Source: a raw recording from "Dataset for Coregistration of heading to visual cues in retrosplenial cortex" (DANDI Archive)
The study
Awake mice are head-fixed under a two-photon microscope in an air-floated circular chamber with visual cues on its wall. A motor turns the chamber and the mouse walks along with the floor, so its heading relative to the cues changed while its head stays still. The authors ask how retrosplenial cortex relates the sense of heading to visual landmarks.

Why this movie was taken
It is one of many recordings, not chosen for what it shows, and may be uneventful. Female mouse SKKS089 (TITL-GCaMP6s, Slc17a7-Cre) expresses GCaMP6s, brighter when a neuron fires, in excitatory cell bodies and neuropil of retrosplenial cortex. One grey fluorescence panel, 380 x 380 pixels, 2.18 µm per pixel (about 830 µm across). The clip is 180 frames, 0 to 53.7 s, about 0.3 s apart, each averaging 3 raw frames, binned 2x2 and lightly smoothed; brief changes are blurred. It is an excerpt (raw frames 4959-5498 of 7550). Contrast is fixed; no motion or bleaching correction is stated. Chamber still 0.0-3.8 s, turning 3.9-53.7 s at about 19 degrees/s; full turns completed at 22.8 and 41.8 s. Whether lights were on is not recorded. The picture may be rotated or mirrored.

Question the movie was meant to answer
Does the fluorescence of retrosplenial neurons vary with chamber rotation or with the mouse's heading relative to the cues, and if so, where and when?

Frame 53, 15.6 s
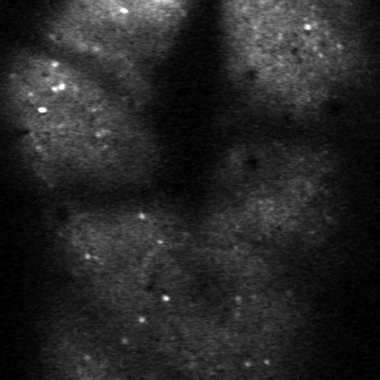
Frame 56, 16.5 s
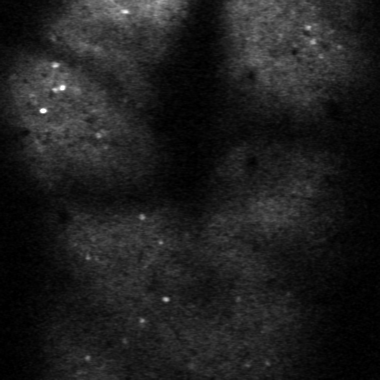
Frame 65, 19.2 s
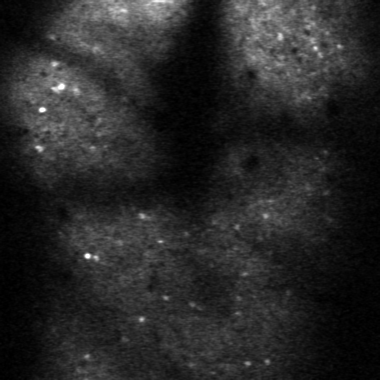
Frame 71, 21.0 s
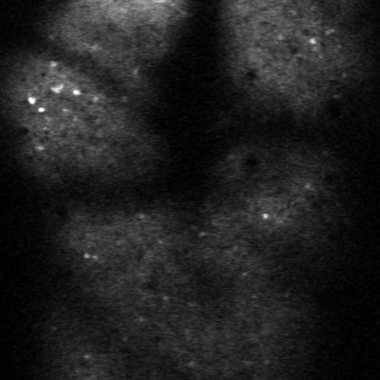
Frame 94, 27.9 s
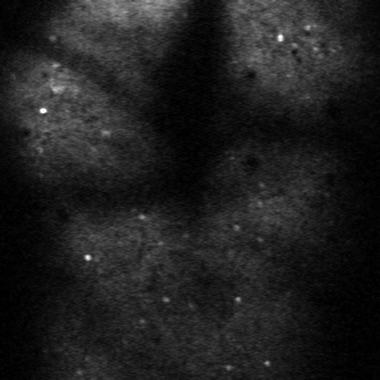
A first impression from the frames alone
Focus slips and strong surges may recur every half turn, near two opposite headings. From the noted times and a 19.0 s turn, the slips at 15.3, 35.1 and 53.1 s fall near 217, 233 and 214 degrees, and those at 25.8 and 43.2 s near 57 and 27 degrees, roughly opposite. The other two, at 18.6 and 28.5 s (about 279 and 108 degrees), follow a member of the main series by about 3 s and are also roughly half a turn apart. The turn-onset brightening also covers the first 0-45 degrees. The notes concluded that surges ignore heading and reported a 360-degree test, but a 180-degree rhythm is not mentioned. Inference: two similar cue arrangements, a mechanical unevenness of the floor twice per turn, or an internal 8-10 s rhythm of walking or arousal that happens to be close to half a turn. Only a few events support this, the pattern was found after looking, and weaker brightenings at 11.1, 13.2, 23.4 and 39.3 s do not fit it.

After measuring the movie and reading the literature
Brain-image jolts with brightening; heading link unproven
In one recording from a mouse walking on a turning floor, the brain image jolted briefly ten times and brightened more than usual after nine of them; whether this comes every half turn cannot be decided from so short a clip, and five other recordings show no half-turn timing of the jolts, though that test was weak.

No test available here can decide the cause: the clip has no locomotion, pupil or video data, one turning speed, 2.6 turns and an unknown cue layout.

What is seen: a head-fixed mouse walks on a turning floor, and the retrosplenial image jolts by about 1-1.6 pixels (2-3.5 µm). All 7 listed slips are present, 5 strongly and 2 weakly. Slip frames hold 5-26 spots missing from neighbouring frames, against none in 6 quiet frames, and 2-6 at slip-free surges, which suggests tissue moving through focus. Averaging 3 raw frames does not explain the slips: simulated blur raises the correlation with the median frame (0.69-0.77), whereas slips lower it (0.50-0.66). Blur of 3-4 px can, however, mimic the resemblance between slip images (r 0.30-0.41), so that resemblance alone is no proof. Fluorescence then rises: 9 of 10 blindly found jolts exceed the movie's median rise, 5 of 10 the 75th percentile. Of the other movies, one of four with jolts shows this at p<0.05, and in other3 it is absent.

Half-turn timing is undecided. For it: 5 of 7 listed slips fall within 77-105 degrees modulo 180; surges come at 6 of 6 passes of about 92 degrees, the most consistent of 60 phases; autocorrelation at 180 degrees exceeds 99% of random simulations. Against it: the blind search adds jolts at 40, 175 and 117 degrees, and all ten show no fold (p 0.50; two-cluster p 0.97); autocorrelation at a full turn is -0.05, seen in 11% of locked but 54% of random simulations; the second pair recurs at 2 of 5 passes; 0 of 4 testable other movies agree. These tests would find a true series in only 19-41% of cases. The pattern was picked after looking: random placement matches it in 0.7%, 5% after scanning folds, 12% with an internal 9.5 s rhythm. The 2.6-turn excerpt could itself produce an apparent fold.

Most likely, and inferred, irregular movements jolt the brain and a calcium rise often follows (about 60%), with an internal rhythm next (22%). The nearest opened papers are PMC5327464, motion of similar size at locomotion onset, and PMC10278990, fast neuronal calcium rise on an airlifted platform. The source paper reports 180-degree tuning of single cells but, in the passages read, no slips or surges. Only the half-turn timing would be new, and it is unproven.

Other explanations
1) Internal ~9.5 s rhythm of movement or arousal, ~22%: fits the main series, the 6 of 6 surges and the 9.8 s autocorrelation peak; cannot be separated from heading at constant speed; does not explain 3 of 10 jolts.
2) Two similar cue views per turn, ~10%: A-B-A-B walls exist in this study, but this clip's layout and lighting are unknown. Cells repeat at 180 deg (10 of 136 with r>0.6) but at 360 only 2, and most at 480 (17), so no clean lock.
3) Mechanical unevenness twice per turn, ~5%: the same mouse in another session (n=5 jolts) and three other mice or sessions do not show it; a changed rig cannot be excluded.
4) Brightening from focus shift only, ~3%: field-wide rises outlast 1-2 frame slips and 5 of 13 surges have no jolt. Focus shift surely alters the slip frames themselves.

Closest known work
Nearest: PMC5327464 (opened, passages): brain motion tied to locomotion onset, median 1.8 µm; same size, but hippocampus, wheel and measured locomotion.
PMC10278990 (opened, passages): neuronal calcium rises almost at once with locomotion on an airlifted platform; somatosensory cortex.
PMC7318612 (opened, passages): z-motion of several microns changes signals in running mice; V1 synapses.
PMC11136495 (opened, passages): activity aligned to walking and whisking over dorsal cortex.
PMC9761682 (opened, passages): rat retrosplenial cells mirror environment symmetry; single cells.
PMC10082791 (opened): source paper, 180-degree tuned cells, not surges.
Left as new: only a possible half-turn timing of jolts and surges, unproven.

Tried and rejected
Not runnable: locomotion/pupil/video comparison, speed change, full 7550-frame recording, known cue layout; each is needed for a heading or movement cause. Strict slip folding R180 0.45, p 0.67 and surge folding; fold scan and Monte Carlo; population-vector recurrence by heading lag, uninformative since one-turn recurrence is absent in every movie; spectral-surrogate harmonics and per-cell repeats with injected cells, where injected 180-deg cells raised the 360 count from 2 to 20. Power controls, two-cluster test and blur simulation showed that the single-phase R180 test is weak, which is why I withdraw the earlier verdict of 'not supported'. A check failed on a script option and was rerun.

